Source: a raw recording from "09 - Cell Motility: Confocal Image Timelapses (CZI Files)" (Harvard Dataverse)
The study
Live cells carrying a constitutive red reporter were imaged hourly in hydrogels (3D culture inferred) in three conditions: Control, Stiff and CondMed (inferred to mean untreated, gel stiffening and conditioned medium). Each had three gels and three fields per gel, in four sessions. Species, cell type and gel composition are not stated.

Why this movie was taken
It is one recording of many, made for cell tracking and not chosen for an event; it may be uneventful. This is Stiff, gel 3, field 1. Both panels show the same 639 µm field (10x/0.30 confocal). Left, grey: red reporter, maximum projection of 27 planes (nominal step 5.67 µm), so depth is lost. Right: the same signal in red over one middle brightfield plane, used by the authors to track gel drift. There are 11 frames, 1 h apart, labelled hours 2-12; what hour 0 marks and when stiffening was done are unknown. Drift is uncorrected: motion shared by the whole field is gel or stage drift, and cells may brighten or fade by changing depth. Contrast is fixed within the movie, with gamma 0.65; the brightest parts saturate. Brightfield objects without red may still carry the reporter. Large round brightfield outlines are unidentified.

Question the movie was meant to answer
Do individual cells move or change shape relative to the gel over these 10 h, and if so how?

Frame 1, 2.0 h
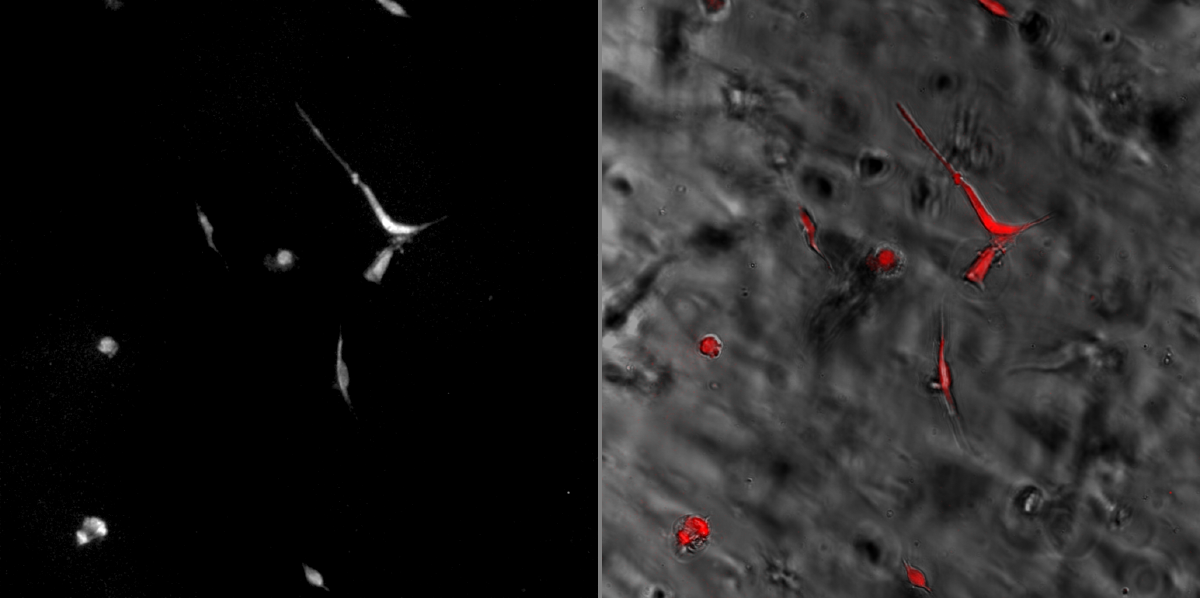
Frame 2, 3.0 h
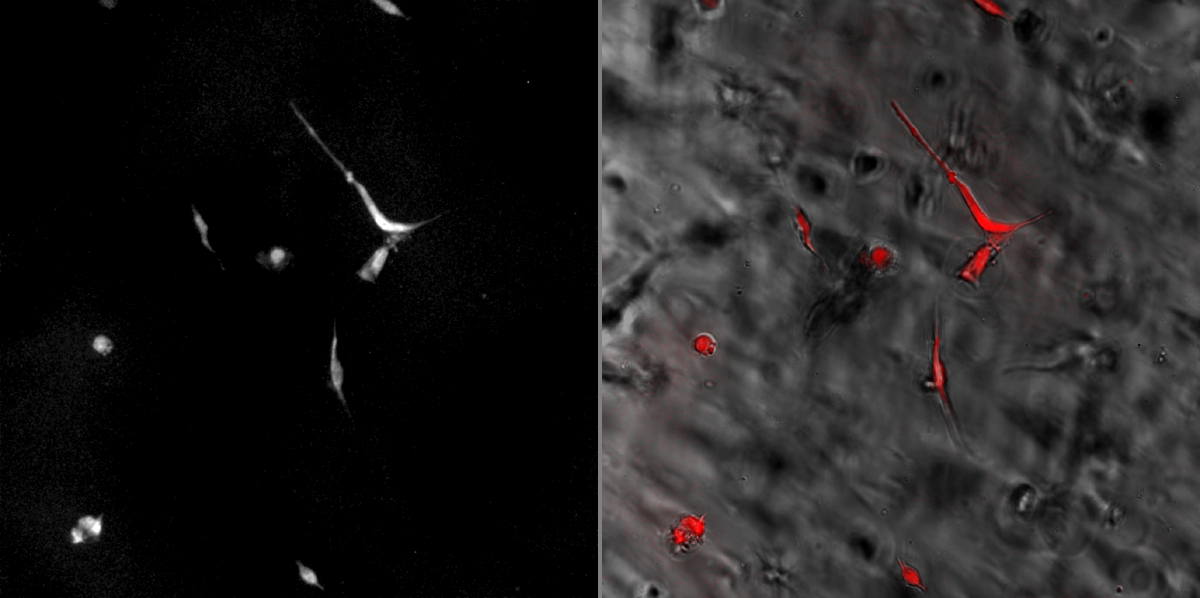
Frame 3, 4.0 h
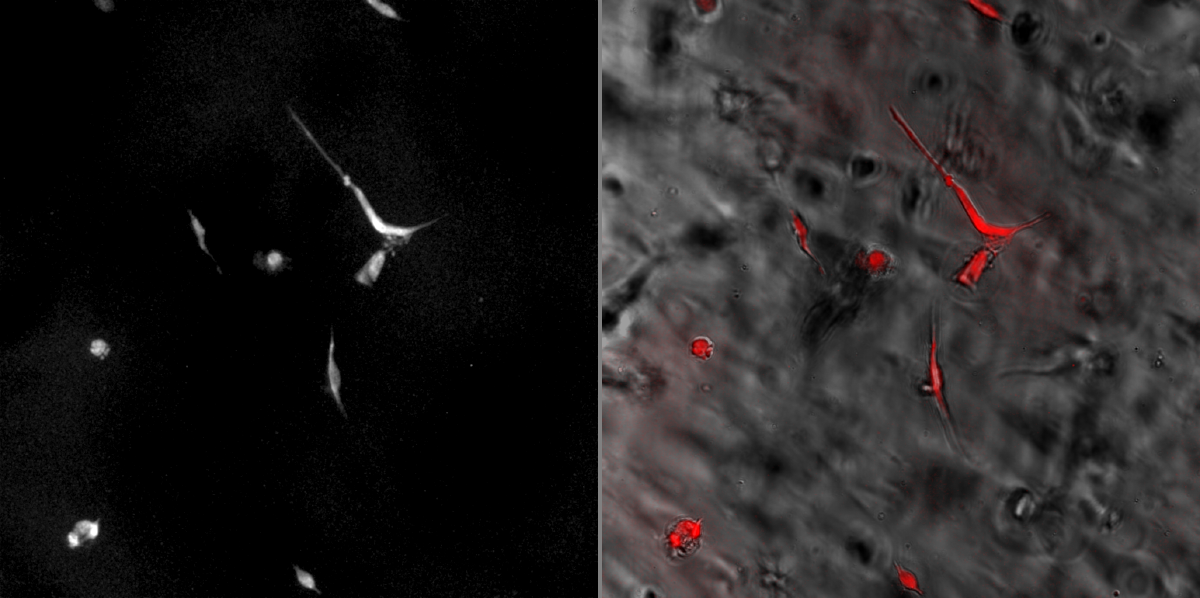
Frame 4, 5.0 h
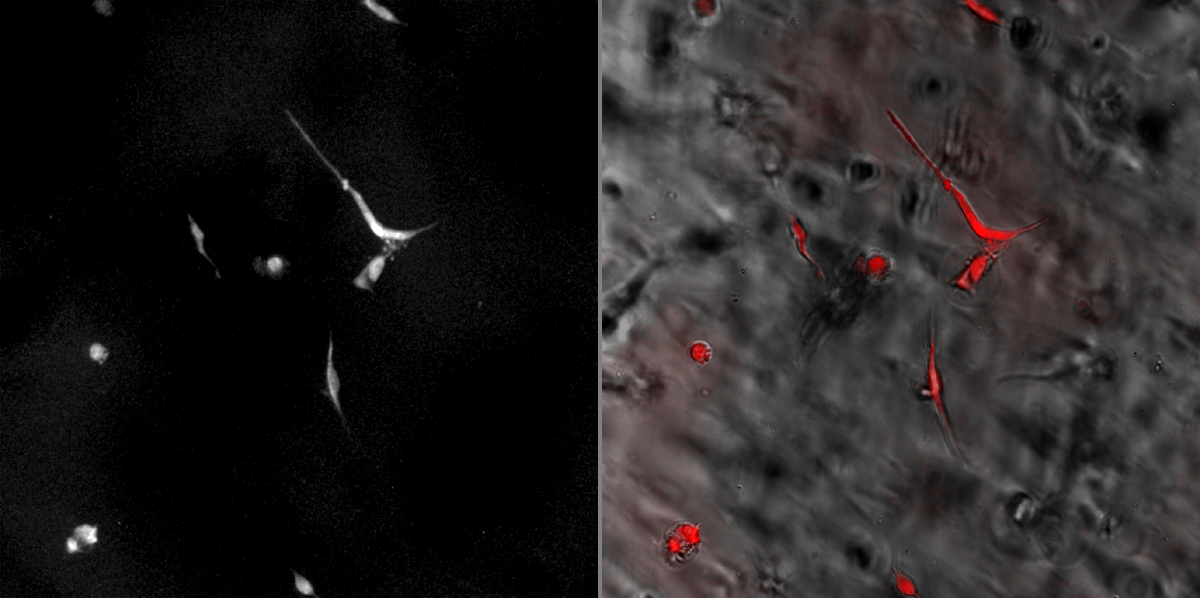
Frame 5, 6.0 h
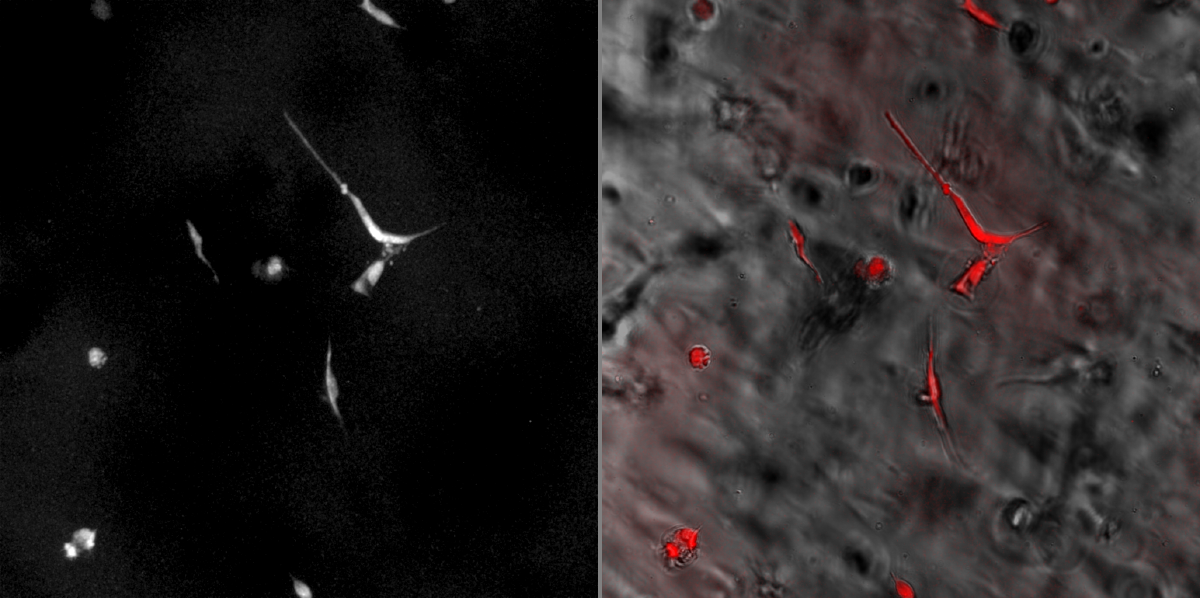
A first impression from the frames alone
The lobe's reporter gathers into a compact mass while its far end stays fixed and fine strands still join it to the spread cell. The frames show reporter in the lobe going from about 32 µm long at 2 h, through two parts at 5 h, to a bright mass of about 18-19 µm at 11-12 h. The forked far end does not move relative to the gel, and the neck thins almost to nothing in the reporter. Ordinary rear retraction would be expected to bring the end in with the body. Inference: cytoplasm drains from an outline that stays adhered, either within one branched cell or in a neighbour rounding up (before division, detachment or death) that leaves an anchored remnant. It is the strongest directional shape change in the movie.

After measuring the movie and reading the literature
A cell gathers inward, leaving its fork behind
Over ten hours, in one lobe out of 35 bright objects examined, fluorescent contents drew into a small bright mass while the lobe's forked far end stayed in place as a dim remnant; whether the mass truly shrank or partly tipped in depth is not settled.

The deciding test could not be run: the z-stack is not available, so three-dimensional length and total signal are unknown. A simulation came out against part of the case. A body of constant length tipping by about 55 degrees would give nearly the same shortening, brightening and projected sum.

What is seen is firm. In one lobe, 1 of 35 bright objects in six movies, an evenly lit body about 30 µm long at half-maximum at 2 h becomes a bright oval of 18-19 µm by 12 h. Its forked far end stays in place within about 2 pixels, after correction for gel drift and a check on nearby gel. The inner end of the mass recedes by about 15 µm while the end near the spread cell hardly moves. The bridge to the fork loses 77% of its reporter and the mass gains 60%, with the total within 180-193 units; unchanged cells scatter by up to about 14%. The fixed-level outline is mostly kept (634, 784, 584 px at 2, 7 and 12 h). In brightfield the fork and left edge persist while the right edge peels back.

Some measurements qualify this. Compaction is not strictly monotonic, the mass saturates at 11-12 h, and the template-matched fork position is offset at 2-3 h. The strands to the spread cell weaken only towards the end in the axis profile; a wider box shows an earlier fall, but includes that cell's dimming edge.

My reading is retraction that leaves a remnant behind, about 0.6. The alternative, tilt of the body away from a fixed fork, gets about 0.25. The fork and edge strip in brightfield favour retraction. Adhesion, cytoplasmic flow, one cell or two, and death are untested. Mitosis is unlikely: it would have to last ten hours without division, and cells dividing in 3D collagen usually withdraw protrusions.

The full event appeared in none of five other movies. The numerical sign alone was met by 4 of 35 objects, two of them in a Control gel; one of these really does concentrate reporter inside a largely kept outline. So nothing here is tied to stiffening.

The record reports no cell behaviour and no paper was found. The nearest paper opened shows apoptotic cells leaving anchored footprints, including in 3D matrix, within about 1-4 hours. What is left as new is one slow example with a broad fork and no known trigger. That is a modest addition until the stack, a nuclear label and a death marker are examined.

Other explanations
The body tilts or moves in depth while the fork stays: about 0.25. For: simulation reproduces the numbers; the stack's axial resolution is poor. Against: brightfield change within one plane and a persistent edge strip. The z-stack decides.
Two overlapping objects, a body moving off an unchanging remnant: about 0.25, overlapping with the first explanation. For: sharp border from 3-5 h. Against: one even body at 2 h.
Mitotic rounding: about 0.05; at least 10 h and no division.
Drift, bleaching or display artefact: below 0.03; five comparison cells rise and fall together.

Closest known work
PMC12528690 (opened by passages), nearest: apoptotic cells retract and leave a substrate-anchored membrane footprint, also for fibroblasts in 3D matrix. Same: body retracts, remnant stays inside the old outline. Differs: apoptosis induced and marked; images at about 1-4 h; thin many-branched remnants that form vesicles. Left as new here: one slow (10 h) broad fork with no applied death stimulus recorded and no death marker.
PMC10165398 (opened by passages): retraction fibres; tips stay in mitosis but slip in enzymatic detachment. Differs: HeLa cells on a substrate, thin fibres.
PMC4872764 (opened by passages): cells dividing in 3D collagen mostly withdraw protrusions and lack residual actin fibres, which argues against mitosis.
PMC6863396 (opened by passages): fast rear retraction in 3D matrix with few small retraction fibres. Differs: here the far end stays.

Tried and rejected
Drift, brightness changes and bleaching were rejected as causes. Signal conservation as proof against tilt was dropped after simulation. The idea that compaction is unique to this lobe or to stiffening was dropped: 4 of 35 objects meet the numerical sign, two in Control. Of those, (373,341) in this movie barely changes area when remeasured (316 to 290 px) and Control (462,64) did not shrink (190 to 211 px), so thresholds matter; Control (205,286) is a real redistribution (629 to 338 px, outline 1710 to 1298). A granular lobe in Control Gel3 field 2 keeps its size (97 to 103 µm2). Reporter withdrawal from a process in CondMed Gel3 field 2 was not counted, because depth was not controlled.

